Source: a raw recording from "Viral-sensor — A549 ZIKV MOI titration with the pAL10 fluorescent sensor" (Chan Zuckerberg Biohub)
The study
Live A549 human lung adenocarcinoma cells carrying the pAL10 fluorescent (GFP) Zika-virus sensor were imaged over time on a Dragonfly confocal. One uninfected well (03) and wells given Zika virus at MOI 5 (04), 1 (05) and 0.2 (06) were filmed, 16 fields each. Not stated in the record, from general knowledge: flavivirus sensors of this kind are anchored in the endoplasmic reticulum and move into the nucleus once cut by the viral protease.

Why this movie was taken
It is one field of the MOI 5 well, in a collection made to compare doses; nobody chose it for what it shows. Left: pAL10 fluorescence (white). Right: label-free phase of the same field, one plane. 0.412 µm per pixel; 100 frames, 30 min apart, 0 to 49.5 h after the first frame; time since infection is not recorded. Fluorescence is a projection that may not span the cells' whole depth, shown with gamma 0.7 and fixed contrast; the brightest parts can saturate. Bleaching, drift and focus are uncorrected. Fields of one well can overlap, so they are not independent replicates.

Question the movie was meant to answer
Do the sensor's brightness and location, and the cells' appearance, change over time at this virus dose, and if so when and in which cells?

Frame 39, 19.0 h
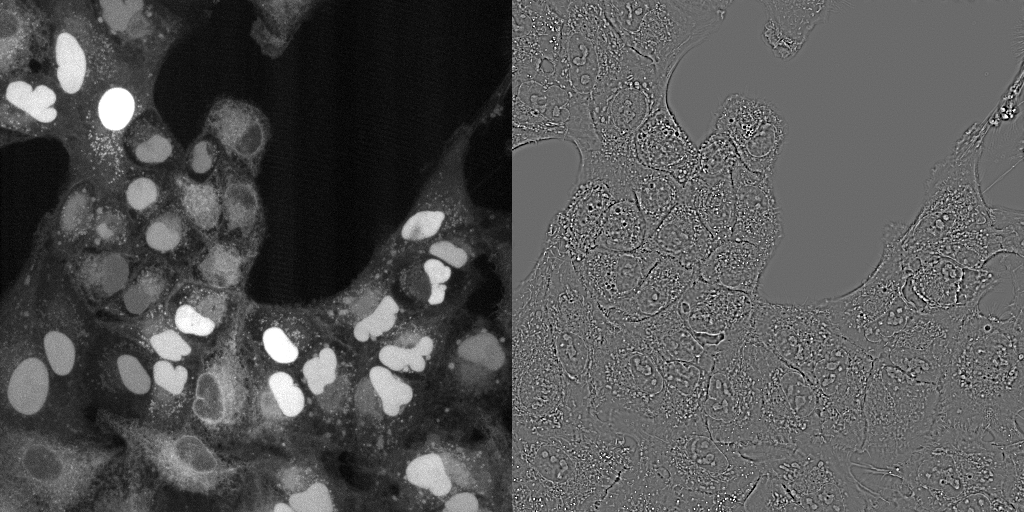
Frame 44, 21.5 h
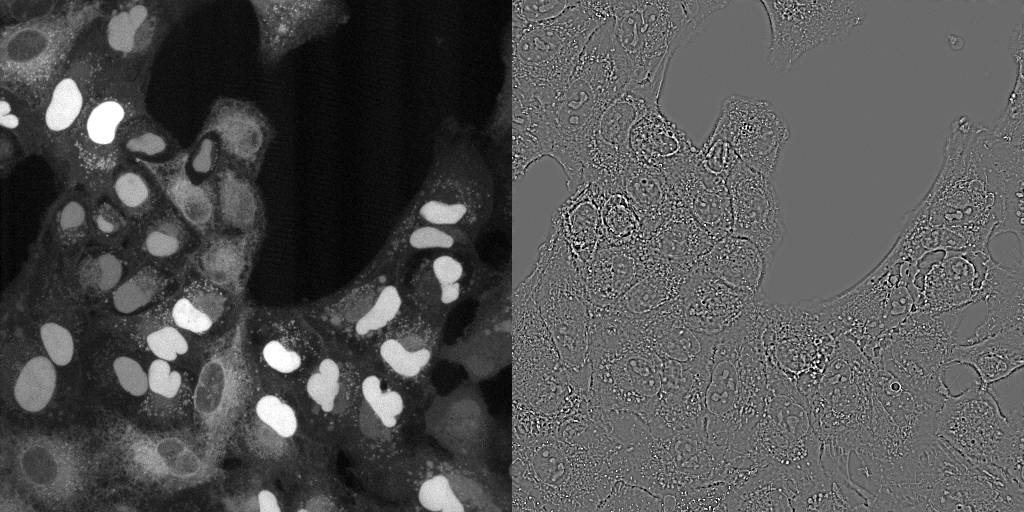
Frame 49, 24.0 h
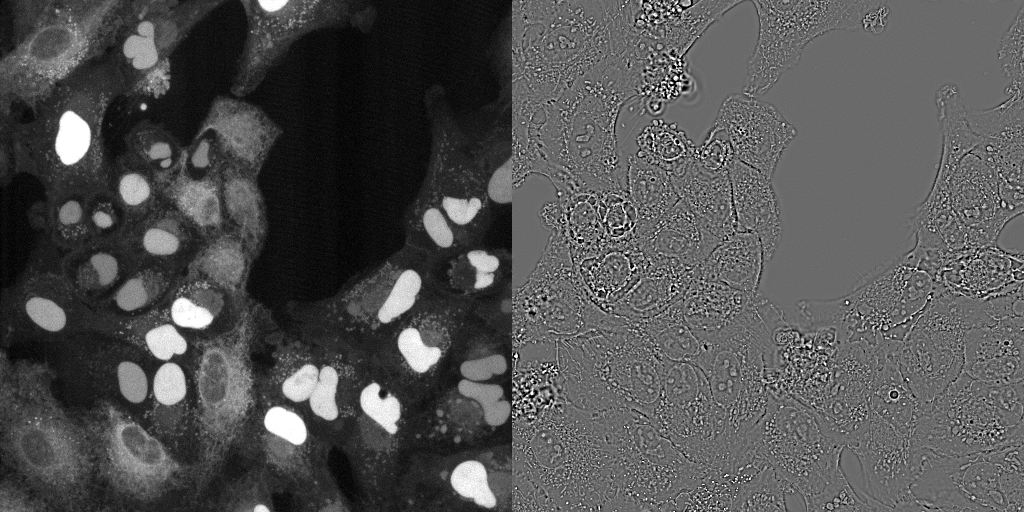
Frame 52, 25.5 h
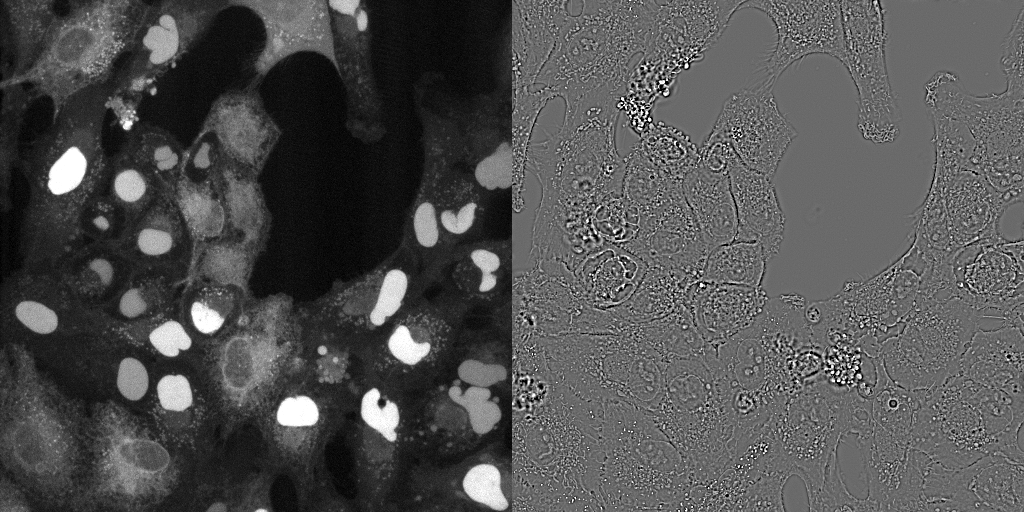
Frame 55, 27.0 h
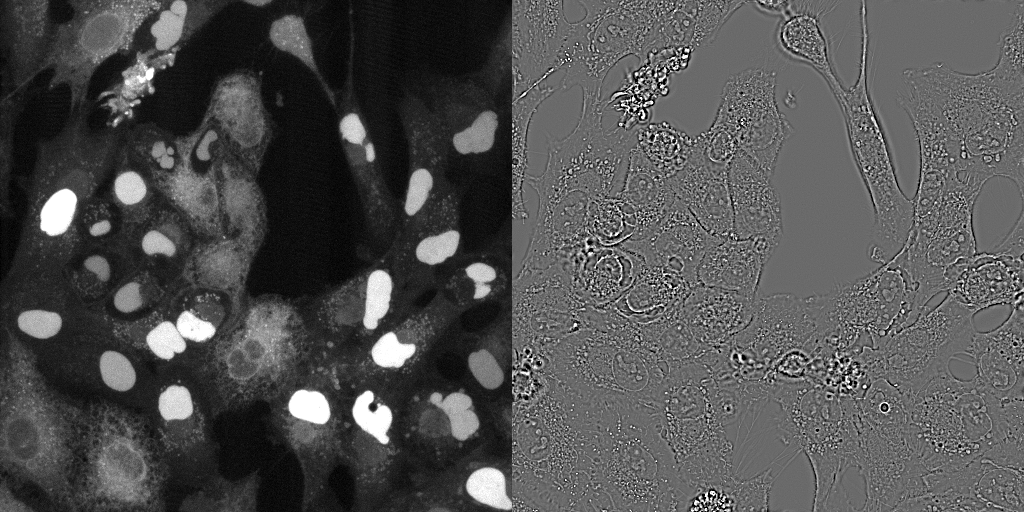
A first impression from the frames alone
Some sensor-poor halos beside crescent nuclei could be cells lying inside neighbours, rather than simple vacuolation. Frames: filled nuclei become crescents next to dark rings. At 24-28.5 h the lower haloed cell is a round body with its own nucleus, juxtanuclear mass and puncta, bounded by a thin concentric rim. Its nucleus fragments, packs against the neighbour's nucleus at 29.5 h, and shrinks to a small remnant beside that intact nucleus at 30 h. Established: a rounded cell in a clear space next to a crescent host nucleus is the classic look of a cell-in-cell structure. Inference: entosis or engulfment of infected cells is possible and would explain why the halo lasts for hours and then ends locally. Contraction, vacuoles, or one cell lying over another could look identical in a projection, so confidence is low to moderate.

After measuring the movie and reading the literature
Haloed infected cells: no engulfment shown, dying likelier
Zika-infected cells that seem to sit in dark rings inside their neighbours are, in the three cells examined in this movie, more likely dying in place between their neighbours than swallowed by them, but without a membrane marker or depth images this cannot be settled.

The deciding test, whether a second plasma membrane surrounds a haloed cell, cannot be run: there is no membrane marker and no z-stack. Halo scoring in controls was also not run.

The first reader saw something real. Three activated cells in this field sit in sensor-poor rings, and the lower one looks like a round cell with a thin outer rim at f50-f59. The evidence offered for cells inside neighbours does not hold. In adherent entosis the host's nucleus becomes the crescent (PMC5624876). Here, in 3 of 3, the bright nucleus belongs to the haloed cell; in the lower cell it bends round that cell's own juxtanuclear mass from about f34. A neighbour's nucleus bent round a halo was seen in 0 of 3, and entry in 0 of 3, though only the lower cell was followed back before its halo. One of the three blebs into open medium, and another sits where several cell borders meet.

When the fluorescence vanishes, out-of-focus debris appears at the same site, in 2 of 2 cells measured: coarse phase contrast rises from 5.9 to 13.0 (lower, f59-f62) and from 5.2-7.6 to 13.0 (upper, by f59), against 3.1-4.4 in an intact cell. Debris stays nearby afterwards. The shrinking remnant therefore need not mean digestion. That debris lies above the layer is inferred. Escaping entotic cells could look similar.

Several measurements do not help my reading. The lower halo (11-21 units) is above cell-free ground (3.5-4.4), but rings round other activated nuclei range from 3 to 46, so sensor level cannot separate cytoplasm from vacuole. Halo patches are textured in phase. The lower cell's concentric phase line at f58-59 fits enclosure too.

The fluorescence is a projection: overlap could produce the rim, the f60 nuclear overlap and the apparent loss of a nucleus that moved out of the projected depth. It is less able to explain the matching single-plane phase outline.

A similar haloed nucleus in one MOI 1 cell has a chambered halo in phase; its end was not seen. Two MOI 5 and two uninfected fields were viewed only as small sheets.

I favour death in place, about 65%, with projection overlap about 20% and cell-in-cell about 10%, the last for the lower cell only. Viral cause and type of death are untested. The nearest opened paper, PMC5850402, already reports death after translocation of a similar sensor in A549 cells. What remains is a caution: a dark ring round a filled nucleus is not evidence of engulfment by itself.

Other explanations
1) Cell-in-cell (entosis, or engulfment of a dying cell), about 10%, a serious candidate only for the lower cell (1 of 3). For: round body, concentric rim, duration (lower clear ring 4.5 h, upper about 9.5 h) within published entosis stage times of 1, 7, 3, 3 and >24 h; 4 of 13 inner cells there left the vacuole, so exit does not exclude it. Against: entry 0 of 3, bent host nucleus 0 of 3; one cell open to the medium; upper halo where several cell borders meet. 2) Overlap of cells in projection as the main cause, about 20%. For: the rim is neighbours' ER and nuclei overlap at f60. Against: phase, a single plane, shows an outline or retraction at the halo. 3) Other, about 5%: mitotic rounding does not fit (filled nucleus for hours without division); saturation or display alone does not fit, since halos have matching phase structure.

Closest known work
Nearest opened: PMC5850402 (passages). Same: A549, Zika, protease-cleaved GFP reporter moving to the nucleus, live imaging, infected cells dying (over 50% within 16 h of translocation, scored in DIC). Different: retrieved passages describe no halos, enclosure or debris leaving the layer. What is left as new: only the warning that a sensor-poor ring round a filled nucleus can imitate engulfment, from 3 cells. Others opened by passages: PMC9555206, ZIKV vacuoles in neural progenitors by electron microscopy, citing Monel et al. 2017 for vacuolating death in HeLa, fibroblasts and astrocytes (Monel not opened); PMC5624876, entosis in adherent A431 and MCF7 with crescent host nuclei, no virus; PMC5505699, mitotic entosis, no virus; PMC10066035, EV-A71-infected cells extruded from colonoids. Abstract only: PMC13614396, rhinovirus-infected airway cells extruded; PMC7708840, dense central ER in ZIKV infection. No ZIKV cell-in-cell report appeared in checks.

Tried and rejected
Automatic nucleus tracking merged or jumped to a neighbour. Radial median profiles mixed neighbours and gave no conclusion. Automatic darkest patch for the upper halo fell in the open gap; the f44 hand patch missed the halo. The fall in bright lower-nucleus area at f56-f59 (89, 66, 36 um2) is not taken as proven fragmentation, since the nucleus looks whole at f60; depth movement is possible. Sensor level was tried as a test of cytoplasm versus empty vacuole and does not discriminate well. Not run: crop-level halo scoring in the other MOI 5 and uninfected fields.

